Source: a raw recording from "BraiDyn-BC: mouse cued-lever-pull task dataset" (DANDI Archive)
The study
Water-restricted, head-fixed mice learned over 15 sessions to pull a lever with the right forelimb after a tone for water, while the whole dorsal cortex was imaged through the intact skull. The same mice were also imaged at rest and, later, under anaesthesia with sensory stimuli.

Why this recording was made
It is one of many, an awake resting-state session after the day 7 task; nobody chose it for what it shows. Female VGluT1-Cre::Ai162 mouse, 201 days old, satiated; no tones or rewards, lever free to pull. GCaMP6s in excitatory neurons reports population calcium activity, not single cells. Left panel: blue-excited fluorescence, fixed contrast. Right panel: blue minus violet dF/F against each pixel's 25th percentile in this clip, -7.8% (black) to +29.7% (white), brighter = more active; some blood-flow signal may remain on vessels. Olfactory bulbs top, visual cortex bottom, left hemisphere left; the picture may be rotated or mirrored. The excerpt runs 0-59.4 s, about 0.3 s per frame (9 raw frames averaged), so faster changes are blurred. No spatial scale. Lever pulls fell within 4.5-8.8, 14.5-16.7, 21.0 and 39.6-48.5 s; no licks. Load-sensor movement (session average 1) was highest at 6-8 s (4.1), 16-18 s (2.4) and 40-44 s (3.4, 3.2).

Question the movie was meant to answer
How does activity across the dorsal cortex vary at rest, and how, if at all, does it relate to spontaneous lever pulls and body movement?

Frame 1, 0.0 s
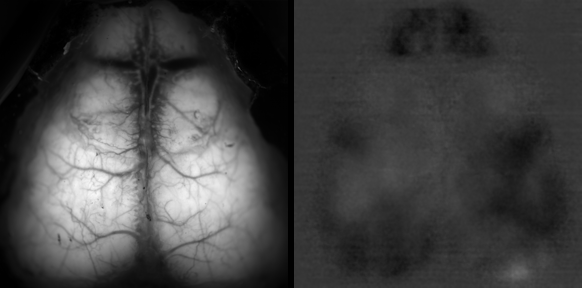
The excitatory neurons of both dorsal cortical hemispheres are being filmed through the intact skull, from the olfactory bulbs back through frontal motor and somatosensory areas to retrosplenial cortex along the midline and visual cortex at the rear. When these cells fire, calcium enters and GCaMP6s brightens; each pixel pools many cell bodies, dendrites and axons, and the slow indicator smooths their spiking. The surface veins and midline sinus stand out because haemoglobin absorbs light, which is why violet-excited signal is subtracted.

In awake mice generally, thalamocortical and callosal loops keep such activity fluctuating without a task, and movement and arousal often recruit much of the cortex. This satiated animal has a free lever but no tone or reward, so the recording asks how far spontaneous pulls and body movement account for these fluctuations.

The cortex begins quiet, before the first listed pull at 4.5 s: most of it sits near its own low baseline. The olfactory bulbs, lateral cortex (more extensively in the right hemisphere) and left posterior cortex lie below it. One small patch at the right posterior edge, probably visual cortex, is modestly raised, so the hemispheres are not perfectly matched; local activity or residual blood signal could explain that.

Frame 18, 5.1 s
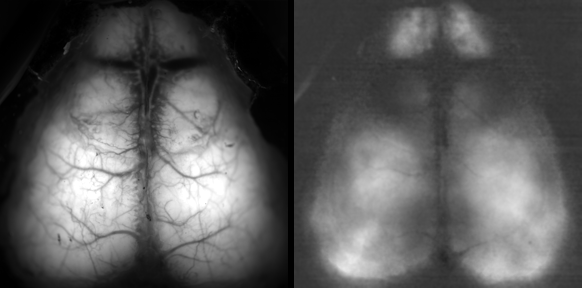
The cortex moves from quiet to strong, bilateral activity in stages, beginning before the first pull at 4.5 s. Anterolateral and frontal cortex on both sides activates from 0.6 s, peaks near 1.2 s and fades by about 2.1 s, while visual and lateral somatosensory cortex rises modestly. The anterolateral territory returns more strongly at 3.3 s together with most cortex except medial areas, then frontal cortex falls below its baseline by 4.2 s. Probable limb somatosensory and visual areas peak around 3.9 s, dip, and climb again once pulling starts; at 5.1 s they are strongest and small medial frontal patches are recovering.

In other mice, motor and limb cortex activity changes seconds before self-initiated pulls and limb movements (PMC9671502), so preparation is possible; whisking or small postural movement is another explanation, although body movement was still below average. The hemispheres' near-symmetry suggests callosal coupling or shared arousal input more than a command to one forelimb. Limb feedback may add to the posterior rise after 4.5 s. The olfactory bulbs climb from about 3 s, perhaps as sniffing drives mitral and tufted cells. Vessel outlines indicate residual blood signal, so the frontal dip need not mean neuronal suppression.

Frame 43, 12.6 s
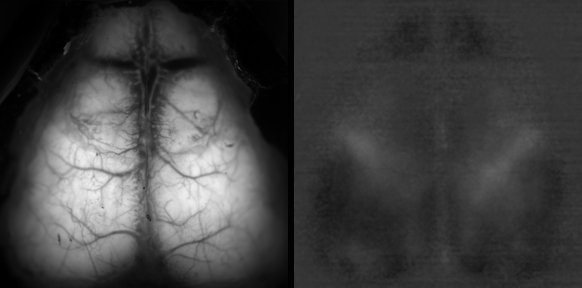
The cortex holds its activity through a cluster of brief pulls and peak body movement, then falls quiet soon after. From 5.4 to 9.0 s the probable limb somatosensory cortex stays active on both sides, peaking at 5.7 s (24% left, 21% right), while visual cortex fades from its 5.1 s peak. This sustained phase fits touch and proprioceptive feedback from moving limbs, with arousal adding to it. The left side is somewhat stronger until about 7 s, as right-forelimb feedback could produce, but the right is strongly active too and matches or exceeds it from 7.5 s, so posture or whole-body movement probably contributes.

Between 9.0 and 10.2 s, just after the last pull ends at 8.8 s, most cortex drops to near baseline, the left side first: at 9.6 s left limb cortex has fallen to 6% while the right holds 12%, and by 9.9 s left lateral and frontal cortex lies below baseline. One-sided limb use or posture could explain that lag, as could uneven blood signal. The olfactory bulbs peak again at 9.3 s, then dip below baseline by 11.1 s, perhaps as sniffing slows.

From about 11.7 s faint bilateral somatosensory activity appears, narrowing to mirror-image oblique bands by 12.6 s. With no pull and little body movement, it suggests weak, bilaterally coupled spontaneous activity or small movements.

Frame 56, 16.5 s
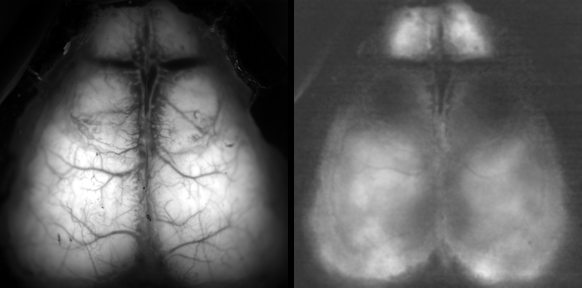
The cortex enters a second bilateral activation in two steps that match two pulls, at 14.5-15.0 and 16.0-16.7 s. First, from 13.2 s, a patch of left lateral somatosensory cortex, probably whisker barrel cortex, brightens alone, with only weak activity opposite. This one-sided activity could reflect whisker touch or spontaneous drive. By 14.4 s, just before the first pull, both sides are rising, and by 14.7-15.0 s lateral and limb somatosensory cortex lead with visual cortex close behind. Activity sags to about 7% in limb cortex at 15.6 s, between the pulls, then limb and visual cortex both rise to 16-19% by 16.2-16.5 s as body movement increases. Stepping with the pulls fits limb feedback plus arousal; activity before each pull could be preparation or early posture change.

Unlike the first episode, no strong frontal surge comes first, and lateral frontal cortex stays near or below baseline. So that surge is not needed for every pull.

The olfactory bulbs jump from below baseline to bright between 14.4 and 15.0 s, sag at 15.9 s, then recover, perhaps with sniffing bouts. The midline vessels switch from dark to bright at 15.9 s, suggesting blood signal contributes too.

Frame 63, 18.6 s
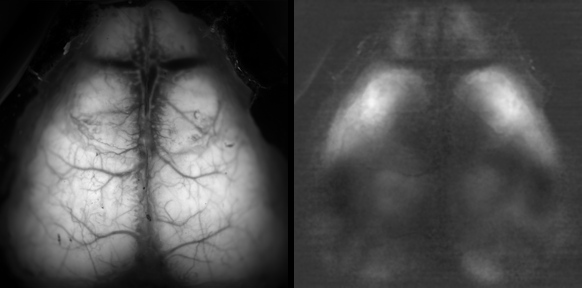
The cortex ends its second activation and switches, within about a second, from a posterior to an anterolateral pattern. After the pull ends at 16.7 s, somatosensory, parietal and visual cortex fades slowly until about 17.4 s, then roughly halves by 18.0 s, so excitatory firing probably fell before that, since GCaMP6s lags spiking. Residual activity lingers in probable limb somatosensory cortex and right visual cortex, while the olfactory bulbs dim through 18.6 s, perhaps as sniffing subsides.

Meanwhile, frontal and anterolateral cortex rises from 18.0 s and forms two strong, nearly matching crescents by 18.6 s, with medial cortex near baseline and the lateral cortex behind them dark. This resembles the earliest anterolateral wave more than the wider 3.3 s surge, but here it follows a pull. Body movement had already dropped to about a third of its average, which weakens the reading as preparation for the lever or gross movement. The territory probably includes orofacial motor and somatosensory areas, so jaw or facial movement that the load sensor misses is a plausible guess, though no licks were recorded; spontaneous, callosally coupled activity could also explain it.

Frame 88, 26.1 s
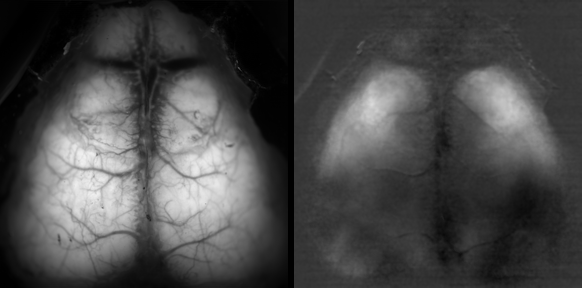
The cortex passes through several distinct bilateral states, only one of which coincides with a pull. The anterolateral crescents weaken until 19.5 s, surge again to about 17% at 20.1 s, then widen over 0.6 s until almost all dorsal cortex is active at 20.7 s, just before the brief 21.0 s pull. This order fits preparation or rising arousal, with movement feedback adding later. Frontal and anterolateral cortex drops out first and sinks below baseline by 22.2 s, while the olfactory bulbs peak at 18% at 21.6 s and outlast the cortex. That separation suggests the bulbs have their own drive, perhaps sniffing; they fade by 23.7 s, when cortex is quiet.

At 24.9 s, with no pull and almost no body movement, visual cortex activates, far more strongly on the right (about 24% against 7%), alongside medial frontal and retrosplenial cortex, while probable limb somatosensory cortex stays dark. Visual input, eye movement or spontaneous drive could explain the asymmetry. Within 1.2 s this pattern collapses and the crescents return. So crescents can lead a pull by under a second or arise in a still animal; they are not specific to lever preparation, and facial movement or a spontaneous, bilaterally coupled network remains likely. Dark midline vessels at 26.1 s suggest residual blood signal.

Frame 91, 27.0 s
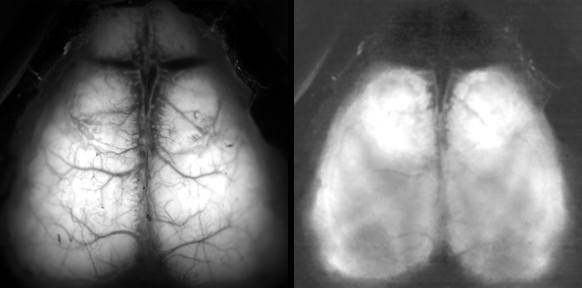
The cortex swings from the anterolateral pattern to near-global activation in under a second, with no pull and with body movement at about a third of its session average. As the crescents fade by 26.7 s, posterolateral cortex, probably visual and its lateral borders, activates on both sides, more strongly on the left, while probable limb somatosensory cortex remains dim. Within about 0.3 s the whole dorsal cortex brightens by more than 10%, most strongly in frontal motor areas on both sides (27%) and least in central visual cortex (14%).

Such a fast, symmetric rise implies near-synchronous excitatory firing. An arousal change or a small movement could recruit it, as could a spontaneous, thalamocortically and callosally coupled event; at 0.3 s per frame, a travelling wave cannot be told from separate activations. Neither lever pulling nor strong body movement is required for cortex-wide activity. The olfactory bulbs move oppositely, dipping below baseline, perhaps as sniffing slows, which argues against a uniform brightness artefact.

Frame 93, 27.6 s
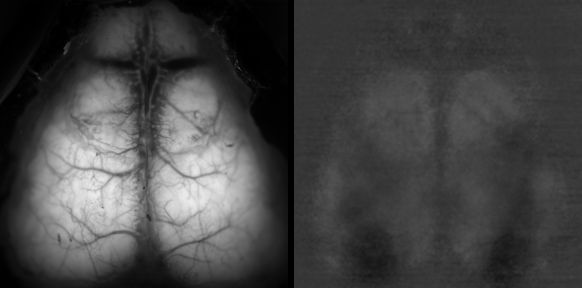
The cortex drops out of its near-global activation almost as fast as it entered it: both hemispheres dim together, from about 21% to 11% by 27.3 s and to near baseline by 27.6 s. Excitatory firing probably stopped across linked areas at nearly the same time, as when a brief shared arousal or thalamocortical drive ends, with no sustained phase like that of the first pull.

The fall is steep for an indicator as slow as GCaMP6s, so an increase in blood volume may add to it. The unsubtracted fluorescence rises and falls in the same way, so the violet correction did not create the event. The regional differences also argue for a neural origin: frontal motor areas remain slightly raised, while central visual cortex sinks below baseline on both sides. That dip could mean reduced firing or a delayed blood-volume increase. The olfactory bulbs recover briefly from their dip, to about 5% at 27.3 s, then settle near baseline.

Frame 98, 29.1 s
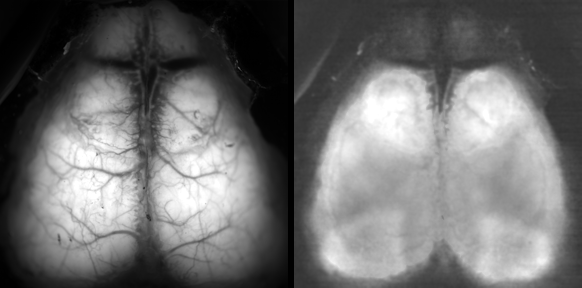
The cortex falls into a shared trough, then swings to a second near-global activation with no pull and with body movement at under half its average. Both hemispheres sink below baseline from 27.9 s, most deeply in lateral cortex and right visual cortex at 28.2 s. All dorsal cortex then lights up by 28.8 s and brightens further to about 20% by 29.1 s, led by frontal motor areas, with the posterolateral visual borders next and central somatosensory cortex weakest.

This repeats the 27.0 s event about 2 s later, at nearly the same size and with frontal areas again strongest, but without the crescents or the posterior lead that came before the first. Alternating quiet and active periods probably reflect thalamocortical and callosal networks pausing and re-engaging together, perhaps with fluctuating arousal; small movements or abnormal synchrony cannot be excluded. Delayed blood-volume increase could deepen the trough, but its abrupt end favours renewed firing.

The olfactory bulbs stay dim, rising only slightly by 29.1 s, consistent with separate drive.

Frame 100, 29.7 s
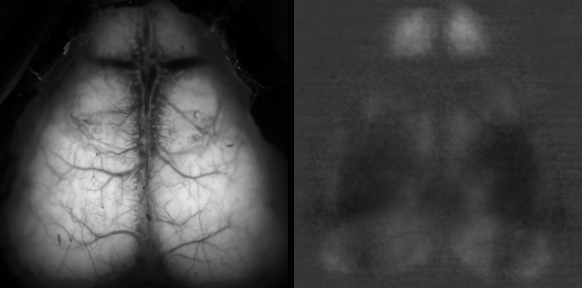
The cortex ends its second near-global activation as abruptly as the first: both hemispheres dim together from about 20% to 8% by 29.4 s and lie near or below baseline by 29.7 s. Excitatory firing probably collapsed across coupled areas, perhaps as a brief shared thalamocortical or arousal drive ended. Frontal motor areas lose nearly all of their 26% signal within 0.6 s, steep for GCaMP6s, so residual blood signal may add to the fall. Lateral and limb somatosensory cortex sinks deepest on both sides, through reduced firing or a delayed blood-volume increase, while medial frontal strips and parts of visual cortex stay faintly raised.

As the cortex falls, the olfactory bulbs brighten by 29.4 s and remain bright, possibly as sniffing resumes and drives mitral and tufted cells. They also recovered, more weakly, as the 27.0 s event ended. That repeat suggests cortex and bulbs may be linked with opposite or delayed timing, perhaps through breathing or arousal, though two cases cannot establish coupling.

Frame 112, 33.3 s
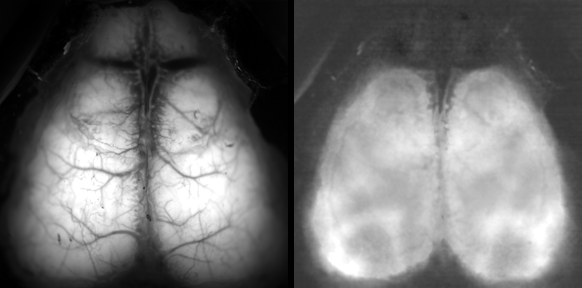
The cortex sinks into a long, uneven trough, then erupts into a third near-global activation, as strong and widespread as the first two (mean about 21%), with no pull and very little body movement (0.1-0.3 of average). Most of both hemispheres lies far below baseline at 30.3 s, probably through reduced excitatory firing, with delayed blood-volume increase deepening it. At 31.2 s a right posterolateral visual patch and lateral somatosensory patches recover, and by 31.5 s medial frontal and retrosplenial cortex joins on both sides, then fades. Retrosplenial cortex belongs to a default-mode-like network in other rodents (PMC9931216), a plausible explanation here.

After a second deep trough at 32.7 s, activity returns weakly at 33.0 s, with central visual cortex lagging, and nearly all dorsal cortex lights up by 33.3 s. It is strongest around the posterolateral visual borders rather than in frontal motor areas, so the pattern is not a copy of the first two. Unsubtracted fluorescence brightens too, so the violet correction alone did not create it. Shared thalamocortical or arousal drive probably re-engages the cortex, though abnormal synchrony remains possible.

The olfactory bulbs dim while the cortex is already low and stay dim at 33.3 s, so bulbs and cortex do not simply oppose each other.

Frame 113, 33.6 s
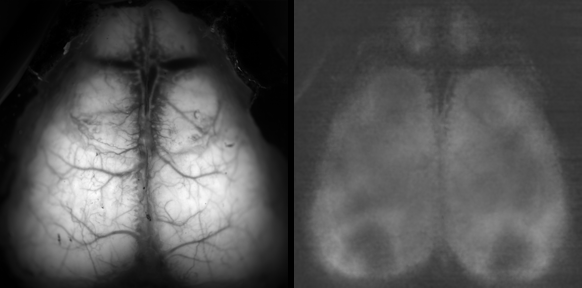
The cortex is already leaving its third near-global activation, and both hemispheres lose most of their signal together within about 0.3 s, from a mean of 21% to 7%. Unsubtracted fluorescence falls too, so a real drop in excitatory firing is likely, probably as a brief shared drive ends. The fall is again steep for GCaMP6s, so blood signal may add to it. Most cortex is still above baseline, as it was 0.3 s after each of the earlier peaks (11% and 8%), so the three events end in the same way, this one slightly fastest. The posterolateral visual borders remain strongest, while central visual cortex is low on both sides, so the event's regional pattern outlasts its peak.

The olfactory bulbs brighten slightly as the cortex dims, as they did when the two earlier events ended, perhaps through breathing or arousal. Such brief, repeated, pull-free events in a nearly still animal could be normal state changes or the abnormal synchrony reported in some other GCaMP6 lines, whose events are likewise large, brief and separated by at least 0.5-1 s (PMC5604087); imaging alone cannot decide.

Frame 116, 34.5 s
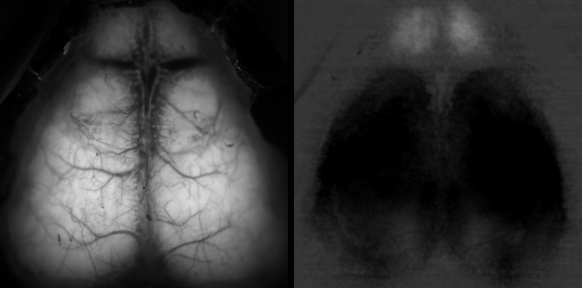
The cortex passes from the third event into a deep, bilateral trough with no listed pull. Most of both hemispheres is near baseline by 33.9 s, but lateral somatosensory cortex, especially on the right, already lies below it. The deficit then spreads through somatosensory and motor cortex, reaching the bottom of the display range by 34.5 s, so its true depth is hidden. Visual cortex and the anterior midline sink least.

Excitatory neurons have probably entered a shared pause, through withdrawn thalamocortical or arousal drive or fatigue and inhibition after the burst. Delayed blood-volume increase could deepen the signal, though the posterolateral visual borders, strongest during the event, are not the deepest now. A simple local blood response scaled to prior activity therefore fits poorly.

The olfactory bulbs brighten further by 34.2 s and stay bright, perhaps with sniffing. That rules out uniform dimming and extends their rise beyond the event's offset.

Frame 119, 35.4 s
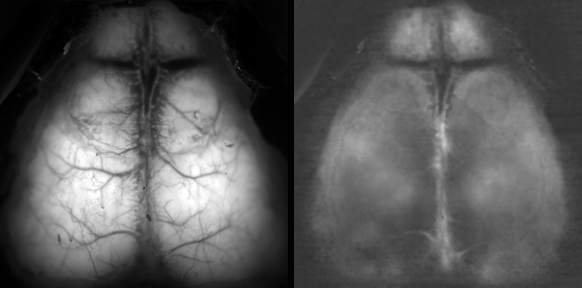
The cortex leaves its trough through a moderate, patterned bilateral activation, with no pull but as body movement recovers to the session average (1.0, from 0.3). Both hemispheres stay deeply depressed at 34.8 s, then most areas reach or slightly exceed baseline together by 35.1 s. So quick a reversal favours renewed excitatory firing, probably from shared thalamocortical or arousal input, over blood volume alone.

By 35.4 s the activity is weaker and less uniform than in the three global events. Anterolateral cortex (about 14%) and paired patches in probable limb or parietal somatosensory cortex are strongest, frontal cortex is moderately raised, and visual and retrosplenial cortex lags. Limb patches with renewed movement resemble the state around pulls more than the 33.3 s burst, so a small postural or limb movement probably contributes.

The midline sinus brightens sharply, as it brightened around earlier pulls, so blood signal contributes. The olfactory bulbs dip at 34.8 s, then rise with the cortex, unlike at the three global onsets; their relation to cortex therefore varies with state, perhaps through sniffing.

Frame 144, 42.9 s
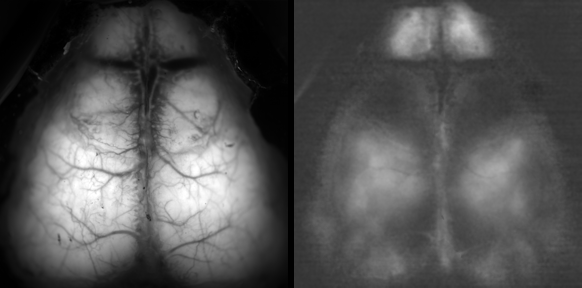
The cortex strengthens its limb pattern without a pull, collapses, and then holds a similar pattern through a series of pulls. Probable limb somatosensory cortex peaks at 36.0-36.3 s (18% left, 22% right), with visual cortex raised, while body movement stays near average. The activity fades by 37.5 s, flickers weakly in lateral and frontal cortex at 38.1 s, and most of both hemispheres lies below baseline by 38.7 s, probably a shared pause in firing, perhaps deepened by blood volume.

From 39.0 s the whole dorsal cortex recovers, and by 39.3 s, just before the 39.6 s pull, anterolateral (15%), frontal (9%) and limb cortex is active together. Frontal cortex then dims to about 3% while limb and visual cortex dominates at 40.5 s. So anterior activity leads and limb activity lasts, consistent with preparation or arousal followed by feedback. Limb activity persists to 42.9 s while visual cortex fades, as in the first pull, during high body movement.

So the limb pattern is not pull-specific; movement matches it better. The midline sinus flashes at 39.0-39.3 s and fades as cortex strengthens, so its blood signal cannot simply explain the patches. The olfactory bulbs brighten strongly with the pulls, perhaps through sniffing.

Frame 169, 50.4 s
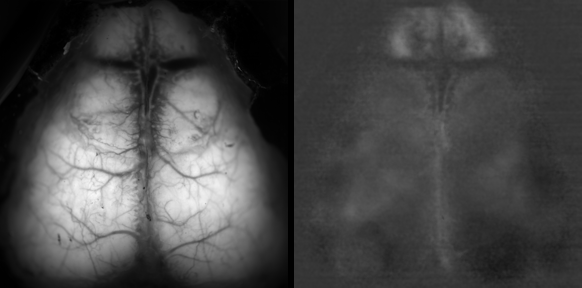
The cortex lets its limb somatosensory activity subside, then recruits a different posterior mix before the last pulls at 48.0 and 48.5 s. Both hemispheres remain active after the pull that ends at 43.6 s, at 8-9% in limb cortex at 44.1 s, and fall to 4-5% by 45.3 s, just after the 40-44 s movement peak. A brief pull at 45.3-45.5 s adds only a weak limb rise, to 6-7%. Limb activity therefore follows the amount of movement better than the lever event alone, consistent with limb feedback and arousal.

Lateral somatosensory patches, perhaps barrel cortex, glow on both sides at 45.9-46.5 s, and at 46.8 s most cortex is at or below baseline. From 47.4 s lateral somatosensory cortex leads on both sides, with a slight frontal rise, and by 48.0 s visual and limb cortex joins at a moderate 9-12%. As this starts 0.6 s before the pull, whisking, posture change or renewed arousal could explain it. Activity fades after 49.5 s and is near baseline by 50.4 s, with right visual cortex below it.

The olfactory bulbs dip from 44.4 to 45.3 s, rebound by 48.0 s and stay bright as cortex fades at 49.2 s, perhaps through a sniffing bout that outlasts the cortical activation.

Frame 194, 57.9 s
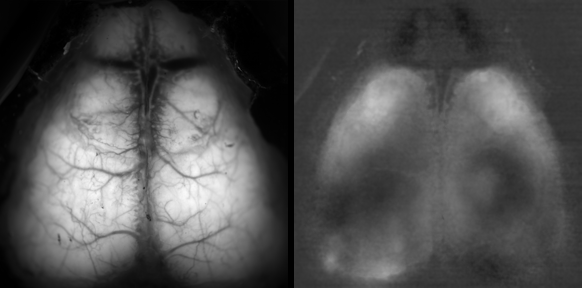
The cortex, with no pull since 48.5 s and body movement at about half its average, returns to the pull-free cycle seen around 26-35 s. Anterolateral crescents form from 51.0 s and peak at 51.9 s. Most dorsal cortex is then active by 52.5-52.8 s, strongest in frontal motor areas with retrosplenial cortex and the posterolateral borders raised, while central visual cortex stays low. This event is only about half as strong (mean 12%) as the earlier global ones. Crescents also came just before the 27.0 s event, so this network may sometimes lead into wider recruitment through thalamocortical or callosal links; facial movement or an arousal shift could drive both stages.

Cortex falls below baseline by 53.7 s, deepest laterally. At 54.6 s visual cortex activates alone with retrosplenial cortex, far more on the right (17% against 6%), repeating the 24.9 s pattern. A deeper somatosensory and motor trough follows at 55.5 s, probably a shared pause in firing, perhaps deepened by blood volume. From 55.8 s visual activity returns on the left only (up to 10% at 56.1 s) while the right stays below baseline. The side reverses within about 1.5 s, so a fixed hemispheric imbalance cannot explain the asymmetry; eye movement or local spontaneous drive could.

The crescents re-emerge weakly at 56.4 s and are strong by 57.9 s. The olfactory bulbs fall below baseline with both crescents, perhaps as sniffing slows.

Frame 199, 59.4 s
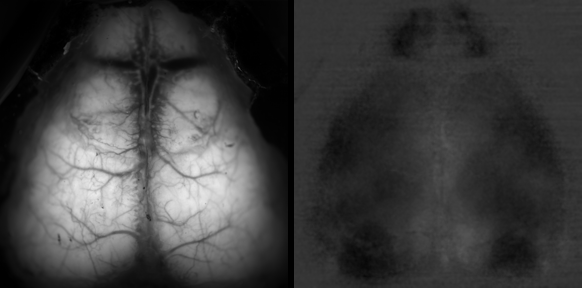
The cortex carries the crescent state into a broader pull-free activation, then shuts down. At 58.2 s visual cortex surges on both sides, more strongly on the left (24% against 17%), while the crescents persist, retrosplenial cortex rises and probable limb somatosensory cortex stays low. The crescents fade first, by 58.5 s; visual cortex follows by 58.8 s. The 27.0 s event also began with crescents, then left-stronger posterior activity, supporting a recurring sequence, perhaps driven through thalamocortical links or by facial movement and arousal.

By 59.4 s visual and anterolateral cortex, the most active regions, are deepest below baseline. Unlike after the 33.3 s event, this fits a delayed local blood-volume increase or post-burst inhibition. The olfactory bulbs stay low throughout, so their rise at earlier offsets is not a rule.

Across the minute, limb somatosensory cortex and the olfactory bulbs follow body movement closely (correlations of 0.8-0.9 and 0.8 over 2 s periods), whereas frontal motor cortex does not (about -0.1). The strongest bilateral events came when the animal was nearly still. Movement thus explains the limb pattern well but not the frontal, anterolateral and global events; face or whisker movement missed by the load sensor, and abnormal synchrony, remain possible.

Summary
Excitatory neurons across the dorsal cortex move through a small set of mostly bilateral activity states, probably coordinated by thalamocortical and callosal connections and by arousal. From a quiet start (0.0 s), anterolateral cortex activated at 0.6-1.5 s, and most cortex surged at 3.3 s. Probable limb somatosensory cortex then stayed active through the first pulls and movement peak, falling quiet by 10.2 s. Similar posterior activity accompanied pulls around 14.7-16.8 s and 40.5-42.9 s. Anterolateral crescents, perhaps orofacial cortex, appeared at 18.6, 20.1, 26.1, 51.9 and 57.9 s; those at 20.1 s widened to most cortex just before the 21.0 s pull. Three near-global activations (mean about 20%) came without pulls at 27.0, 29.1 and 33.3 s, each ending within about 0.6 s, and a weaker one at 52.8 s; troughs followed, deepest at 34.5 s. Limb activity returned without a pull at 35.4-36.6 s. Visual cortex activated mainly on the right at 24.9 and 54.6 s, on the left alone at 56.1 s and on both sides at 58.2 s. Delayed blood-volume changes may deepen the troughs.

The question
The movie answers this partly. Resting activity varies widely: compare the anterolateral state at 18.6 s, the trough at 30.3 s and the limb pattern at 36.3 s. Its relation to behaviour depends on the region. Limb somatosensory cortex follows body movement closely (correlation 0.8-0.9 over 2 s periods), consistent with limb feedback plus arousal; its pull-free rise at 36 s came with average movement. Frontal motor cortex shows no such relation (about -0.1), and the largest global events came when movement was 0.3-0.4 of its average. A frontal or anterolateral rise preceded three of the four listed pulling periods, by 0.3-1.2 s (3.3, 20.1-20.7 and 39.3 s) but not the one at 14.5 s, and similar rises also occurred without pulls. With few pulls, coarse timing, overlapping movement and residual blood signal, the movie cannot separate pulling from movement or show cause.

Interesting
1. Three large, half-second global activations recur within about 6 s in a nearly still animal, followed by deep troughs. One-minute clips of this mouse in its task and of another resting mouse contained no event this large and brief. They could be normal state changes or the abnormal synchrony reported in some other GCaMP6 lines (PMC5604087). I am confident they recur, but not of their cause. Local field potential recordings, pupil tracking and comparison with low-expression or other indicator mice would help.

2. Anterolateral crescents precede wider or visual activation at 20.1-20.7, 26.1-27.0, 51.9-52.5 and 57.9-58.2 s, but not at 0.6-1.5 s. They could mark an orofacial network that sometimes recruits the rest, though in this mouse's task clip the pattern appeared only around the first rewarded pull and not through most licking. Confidence is moderate for the pattern, low for function. Face video, faster analysis of the raw frames and local silencing could test this.

3. The olfactory bulbs follow body movement across the minute (correlation 0.8), yet part from cortex at times: bright at 29.7 s over depressed cortex in a still animal, dark at 57.9 s under strong crescents. In other mice bulb neurons lock to the sniff rhythm even without odour (PMC7378796), so sniffing that rises with movement is a plausible link. I am confident of the correlation in this clip, but sniffing is a guess. Nasal airflow recording, with and without nostril occlusion, could test it.

